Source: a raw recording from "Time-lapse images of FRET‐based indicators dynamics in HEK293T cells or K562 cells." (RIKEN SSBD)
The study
The authors test FRET-based indicators of binding between cells by clustered protocadherins, adhesion proteins involved in neuronal self-recognition. Two separately transfected HEK293T populations are mixed and imaged live 24 h later. The collection compares original with optimized linkers, and matched with mismatched pairs.

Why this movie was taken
It is one of several acceptor-bleaching recordings of a mismatched pair with optimized linkers. One cell population expresses mouse γB2γA3 chimera (γB2 with EC2-EC3 from γA3) carrying the donor mTurquoise2 in EC1; the other expresses γB2 carrying the acceptor Venus in EC5. Both lack the intracellular domain. Top, cyan: donor, 405 nm excitation. Bottom, yellow: acceptor excited directly at 515 nm, not a FRET channel. Both panels show the same 27.6 x 7.2 µm field in one confocal plane (60x). 60 frames, about 1.04 s apart, 0 to 61.7 s. Between frame 10 (9.4 s) and frame 11 (10.5 s), a 515 nm pulse was aimed at an undrawn 2.8 µm circle, about 48% from the left and 44% from the top of each panel. Donor brightening there would indicate FRET. Lightly smoothed, fixed contrast per channel, no drift or fading correction.

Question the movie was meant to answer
Does donor signal change in the targeted spot when Venus is bleached, compared with elsewhere?

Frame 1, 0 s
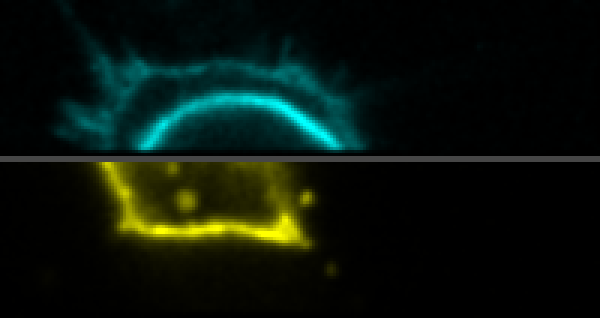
Two HEK293T cells, each carrying one half of an adhesion test, lie edge to edge. Clustered γ-protocadherins are known from other work to bind across cells as antiparallel EC1–EC4 pairs, with EC2–EC3 contributing strongly to partner choice (PMC5001838, PMC5106212). Matched binding should therefore bring mTurquoise2 in EC1 close to Venus in the partner's EC5, allowing energy transfer. Here the donor cell's γB2 has EC2–EC3 from γA3, so its pairing with γB2 should be weak or absent. Destroying Venus tests this: donors in FRET would brighten locally, while unpaired donors should not.

Before the pulse, the donor cell extends a thin, ruffled margin with filopodia. Venus is concentrated along the acceptor cell's facing edge and its corner, which roughly coincide with this dim donor margin, so the membranes touch or nearly touch, though co-location at this resolution does not show binding. The target covers that corner.

The strongest donor signal is a smooth arc set back inside the margin, with no matching Venus edge. The arc is several times brighter than the cytoplasm on either side, which fits plasma membrane seen edge-on, either the wall of the cell body or a contact with a second chimera-expressing cell, better than ER; nuclear envelope is not excluded. Either way it offers an acceptor-free comparison. Venus puncta within the acceptor cell are probably trafficking vesicles. Donor intensity alone cannot yet reveal FRET.

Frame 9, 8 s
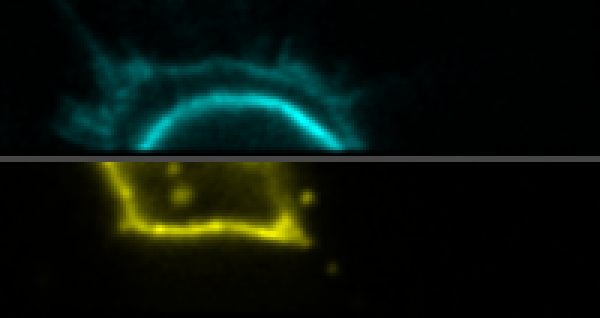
The contact holds its shape before the pulse, and the acceptor gradually loses fluorescence. Venus dims modestly, by about 15%, along the whole facing edge, including the target corner, while the membrane outline barely moves. Such widespread loss over seconds fits photobleaching by the repeated 515 nm imaging better than local endocytosis or loss of binding.

The donor cell's margin keeps its ruffles and main filopodia, with only small flickers at the tips. Its mTurquoise2 does not brighten as Venus fades; the margin dims by roughly 8%, and so does the inner arc, where there is no Venus. This weakly fits the expected lack of pairing, but the Venus loss is too small to test FRET. It does mean that any later donor rise must be judged against a slightly falling baseline.

Inside the acceptor cell, the largest Venus punctum jitters, then shifts about 0.35 µm obliquely, partly away from the contact, mostly after 5 s. A smaller neighbour hops about 0.25 µm toward the contact by 2 s and is back by 4 s. These separate, partly reversing steps support mobile vesicles, although constrained diffusion and motor transport cannot be separated.

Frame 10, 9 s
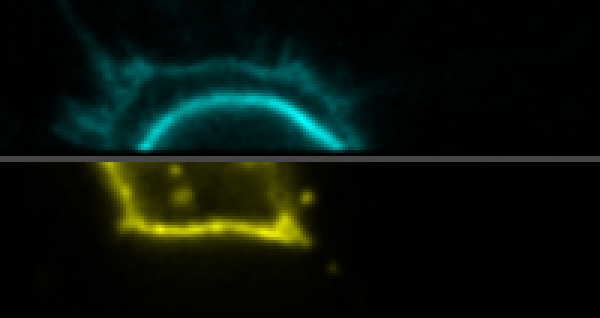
The contact is essentially unchanged over this last second before the pulse, so this frame is the baseline for the test. The acceptor cell keeps its Venus-rich edge and corner, and the donor cell keeps its ruffled margin and inner arc. mTurquoise2 differences are no larger than frame-to-frame flicker, so any later donor rise in the target must exceed that flicker and be absent from the untargeted margin and the arc.

The largest Venus punctum barely moves now, so its earlier shift did not continue as a steady run. That leans slightly toward confined or intermittent movement, though one second cannot rule out a paused motor.

Not all the Venus puncta lie inside the acceptor cell: two sit beyond its bright outline, one of them within the donor cell's footprint. They could be tips of thin acceptor protrusions, shed membrane or material taken up by the donor cell; their near-stillness does not distinguish these.

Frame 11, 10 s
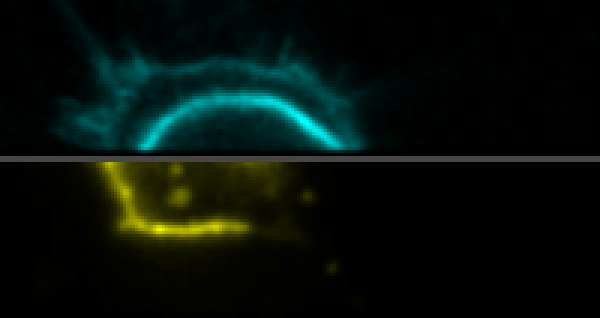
The pulse destroys about nine-tenths of the Venus fluorescence at the acceptor cell's corner, starting the FRET test. The loss takes one frame and is concentrated in the target: the bright facing edge now stops abruptly, while the untargeted edge and side keep over nine-tenths of their signal. A faint ghost of the corner remains, which fits photobleaching of proteins still in place rather than retraction or endocytosis. The sharp border means that unbleached γB2 has not visibly mixed in yet, so lateral exchange is slow on this one-second scale.

The donor cell's margin over the bleached corner keeps its ruffle and filopodia, and mTurquoise2 there stays within 1–2% of its course relative to the untargeted margin and arc, no more than earlier flicker. Donor release should be immediate, so this first frame gives no sign of FRET, as expected for a mismatched pair. A weak effect could still be hidden in this dim signal.

The Venus punctum just outside the corner also dims by about 60% without moving, probably because it caught the pulse's fringe.

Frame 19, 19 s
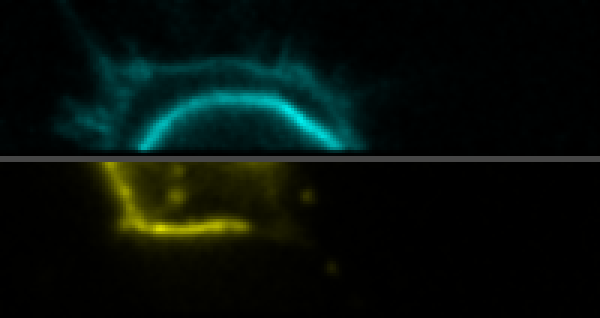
The bleached corner of the acceptor cell stays dark for 9 s, so surface γB2 there is exchanging very slowly. The remaining Venus-rich edge still ends in the same sharp step, with no visible bright γB2 creeping in and no refilling from inside. A freely diffusing membrane protein would typically spread about a micrometre in this time, so most γB2 is probably held in place, perhaps in clusters formed through its extracellular domains; γB protocadherins can pair side by side through EC6 (PMC5106212). Because the construct lacks its intracellular domain, direct cytoplasmic anchoring is less likely. Slow exchange alone does not show binding to the donor cell.

The donor cell gives no convincing delayed FRET signal either: mTurquoise2 over the corner never rises above its pre-pulse level. From about 15 s it fades slightly less than the untargeted margin, a gap of about 3%, only about twice the frame-to-frame flicker and too late for donor release, so the result still fits a mismatched pair.

The largest Venus punctum becomes smaller and dimmer after about 15 s with little sideways movement, and its smaller neighbour dims too, well beyond the fading of the edge. Both have probably drifted out of the focal plane, with some imaging bleaching.

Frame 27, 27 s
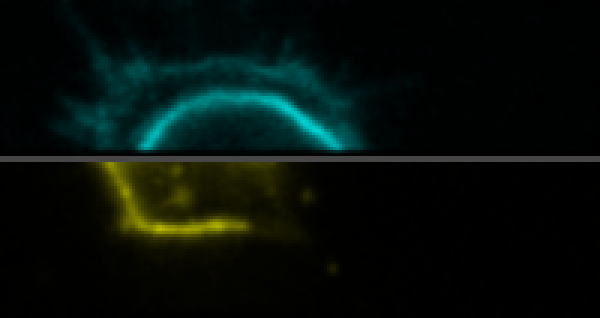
The acceptor cell's bleached corner is still dark about 17 s after the pulse, so γB2 at this membrane remains largely immobile over this time. The Venus-rich edge ends at the same place, and the gap does not visibly refill from its border or from inside the cell. The step in brightness is shrinking only because the untargeted edge and side keep dimming, which fits ongoing imaging bleaching better than exchange into the gap.

The donor cell's inner arc, away from the contact, also fades modestly, so mTurquoise2 is probably bleaching too. The margin over the corner keeps its ruffles and shows no opposing rise, so there is still no sign of FRET.

The largest Venus punctum spreads into a dimmer, irregular patch and shifts about a quarter micrometre parallel to the contact. Defocus alone would not easily make it lopsided; it may be a deforming endosome or several clustered vesicles.

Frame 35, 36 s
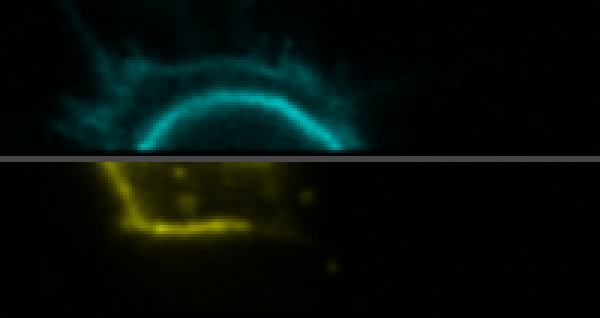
The acceptor cell's bleached corner still has not refilled 26 s after the pulse, strengthening the case that most γB2 there is held in place. The Venus-rich edge ends at the same point, with no visible smear of signal into the gap. Because the untargeted edge keeps dimming too, imaging bleaching could hide a slow trickle of γB2, so the movie rules out fast exchange better than slow exchange.

The donor cell keeps its ruffled margin over the corner. mTurquoise2 there stays level or falls slightly, as along the rest of the margin, so no local gain separates from the shared fading. The result remains consistent with a mismatched pair.

The largest Venus punctum rounds up by about 30 s, then moves roughly 0.3–0.4 µm, partly back toward the contact, mostly after 31 s. This reversal of its pre-pulse direction suggests confined or intermittent wandering rather than sustained transport. Its changing outline still fits either a deforming endosome or clustered vesicles.

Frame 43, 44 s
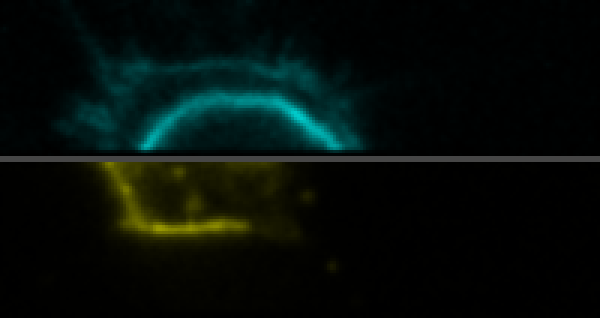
The acceptor cell's corner still lacks appreciable Venus 34 s after the pulse, so γB2 at this membrane continues to exchange very little. The Venus-rich edge keeps its abrupt end. The faint ghost beyond it looks slightly more even, but by no more than flicker and without a gradient spreading from the edge. This could be a small inflow of γB2, residual unbleached protein or slight membrane movement.

The donor cell's ruffle over the corner shows no sustained gain in mTurquoise2; it keeps fading close to the untargeted margin, with single-frame excursions of a few per cent, so the FRET result remains negative within the limits of this dim signal. The inner arc's crest flattens slightly, by less than 0.1 µm, and only in the last second or two (43–44 s). This hints at a flexible membrane but does not identify it.

The largest Venus punctum shifts about 0.35 µm parallel to the contact by 39 s, stalls with small backsteps, then stretches toward the facing edge by 44 s. That supports confined movement of a deformable endosome or vesicle cluster; no fusion with the edge is visible.

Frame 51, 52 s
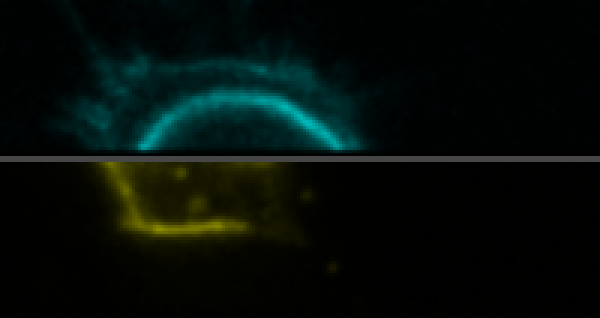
The contact itself barely changes, and the bleached patch of the acceptor cell remains empty. Its corner is still dark 42 s after the pulse, and the Venus-rich edge keeps its end point. The faint ghost does not build up, so the slight evenness seen at 44 s was not the start of visible recovery. mTurquoise2 over the corner shows no sustained gain; one small ruffle patch brightens by about a third only at 52 s, far too late for FRET release and probably membrane flicker.

The donor cell's inner arc returns to its rounder shape between about 45 and 48 s and keeps it. The whole excursion is under 0.1 µm, only slightly beyond the arc's usual wobble, so it shows at most a small, reversible bending of a flexible membrane. Cortical movement, neighbouring organelles or a slight focus change could each produce it, and it does not identify the membrane.

The largest Venus punctum loses its stretch toward the edge by 47 s and rounds up nearly in place, with a brief second stretch near 51 s and no visible fusion, supporting a confined, deformable endosome or vesicle cluster.

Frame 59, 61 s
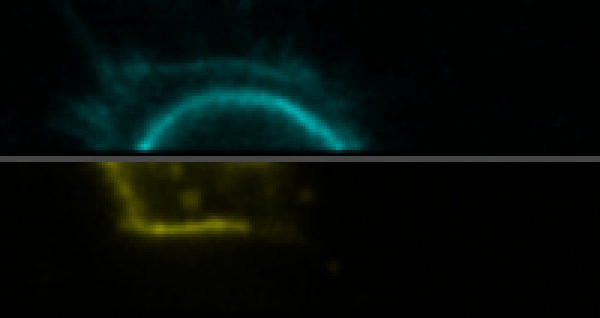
The mismatched contact gives no FRET signal by the end, 51 s after the pulse. The donor cell's bright ruffle patch at 52 s is already gone by the next frames, confirming it as flicker, and mTurquoise2 over the corner is down by about 30%, like the untargeted margin and arc. This fits weak or absent γB2γA3–γB2 pairing. In matched recordings from the same collection, such a pulse raises the donor by about 15–45% at once, so a response of that size would have stood out here; a change of a few per cent in such a dim margin cannot be excluded.

The acceptor cell's corner remains largely dark. A slightly clearer ghost beside the sharp Venus edge is close to flicker. Because the ghost has hardly faded while the untargeted edge has lost about 40% since the pulse, a slow trickle of γB2 or unbleachable haze could be holding it up, equivalent to recovery of less than a tenth of the lost signal.

The largest Venus punctum moves about 0.4–0.5 µm obliquely, away from the bleached corner and from the facing edge, mostly by 56 s, then drifts partly back. A smaller neighbour shifts the same way with similar timing, while the facing edge and outer puncta stay still. The shared movement suggests local cytoplasmic or cytoskeletal motion, adding to independent confined wandering.

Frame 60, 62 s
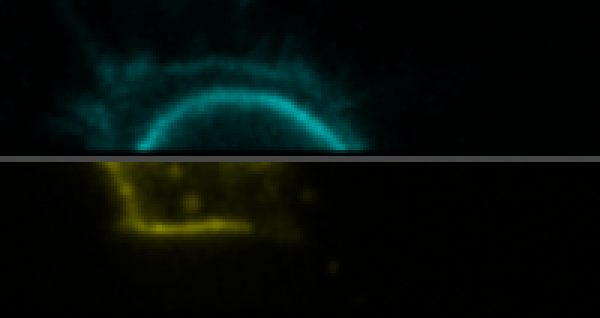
The contact ends the recording unchanged and with a negative answer. In this last second mTurquoise2 in the donor cell's margin over the bleached corner only flickers along with the untargeted ruffles. Destroying Venus therefore released no detectable donor signal, as expected if γB2γA3 and γB2 pair weakly or not at all, within the limits already noted for this dim margin.

The acceptor cell's Venus-rich edge still stops at the same sharp border. The slightly clearer ghost beside it at 61 s has broken into a faint, uneven patch farther along, so it was flicker rather than γB2 entering from the edge. Most surface γB2 thus stayed put for about 51 s, although what holds it remains unknown.

The largest Venus punctum shifts about 0.15 µm toward the facing edge without reaching it, a step within its usual jitter and consistent with confined wandering.

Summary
Two HEK293T cells meet with mismatched γ-protocadherins. Matched partners are known from other work to bind as antiparallel EC1–EC4 pairs (PMC5001838, PMC5106212), which should bring mTurquoise2 in EC1 close to Venus in EC5. Bleaching Venus would then brighten the donor at once.

From 0 to 9.4 s the donor cell's dim, ruffled margin roughly coincides with the acceptor cell's Venus-rich facing edge, while Venus fades gradually, probably from imaging. At 10.5 s the pulse has removed about nine-tenths of the Venus at the acceptor cell's corner, leaving a sharp border and a faint ghost. mTurquoise2 over that corner shows no sustained rise; one ruffle patch at 52 s is brief flicker.

The corner stays largely dark to 61.7 s, so most γB2 there exchanges little. The donor cell's inner arc flattens by less than 0.1 µm at about 43–47 s and then rounds again. The acceptor cell's largest Venus punctum wanders in short, reversing steps and changes shape without visibly fusing with the edge.

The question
No donor gain separates the target from the rest of the cell. Between 9.4 and 10.5 s Venus is largely lost from the corner, yet over the next five frames mTurquoise2 there changes by only about 1% relative to the untargeted margin, within its 1.6% flicker. A gap of about 3% around 15–21 s is late, small and gone afterwards. By the end the target, margin and inner arc have all faded by about 30%, which fits general donor bleaching.

The movie answers no, within its limits. In matched recordings of the same collection the same kind of pulse raises the donor at once, by about 20% and 45% for two γB2–γB2 contacts and about 15% for a chimera–chimera contact, so a response of that size would have been seen. Two other recordings of this mismatched pair give at most small rises, roughly 2–8% depending on correction for fading. The matched controls come from other cells and days, so absent binding still cannot be fully separated from incomplete contact or low expression here.

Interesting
1. The acceptor cell's γB2 hardly exchanges across the bleached border for 51 s, despite lacking its intracellular domain. The border neither moves nor widens, and after allowing for fading the corner regains less than a tenth of its lost Venus. Matched and mismatched contacts in the same collection recover just as little, so matched trans binding is not needed to explain it. Extracellular clustering in cis, known for γB ectodomains through EC6 (PMC5106212), could hold it. I am fairly sure exchange is slow and unsure why. Test by FRAP at contact and free membrane, with cis-interface mutants and a lipid-anchored Venus control.

2. The donor cell's brightest chimera signal lies in an inner arc, not at the contact. It may be edge-on plasma membrane of the cell body, or a contact with a second chimera-expressing cell whose homophilic binding draws chimera away from the mismatched margin; nuclear envelope is also possible. Confidence in any one is low. Test with z-stacks and surface, ER and lamin labels.

3. Two Venus puncta sit beyond the acceptor cell's outline, one within the donor cell's footprint. They could be protrusion tips, shed membrane or material taken up by the donor cell. Confidence in any one is low. Test with z-stacks, membrane dyes and endocytosis inhibitors.

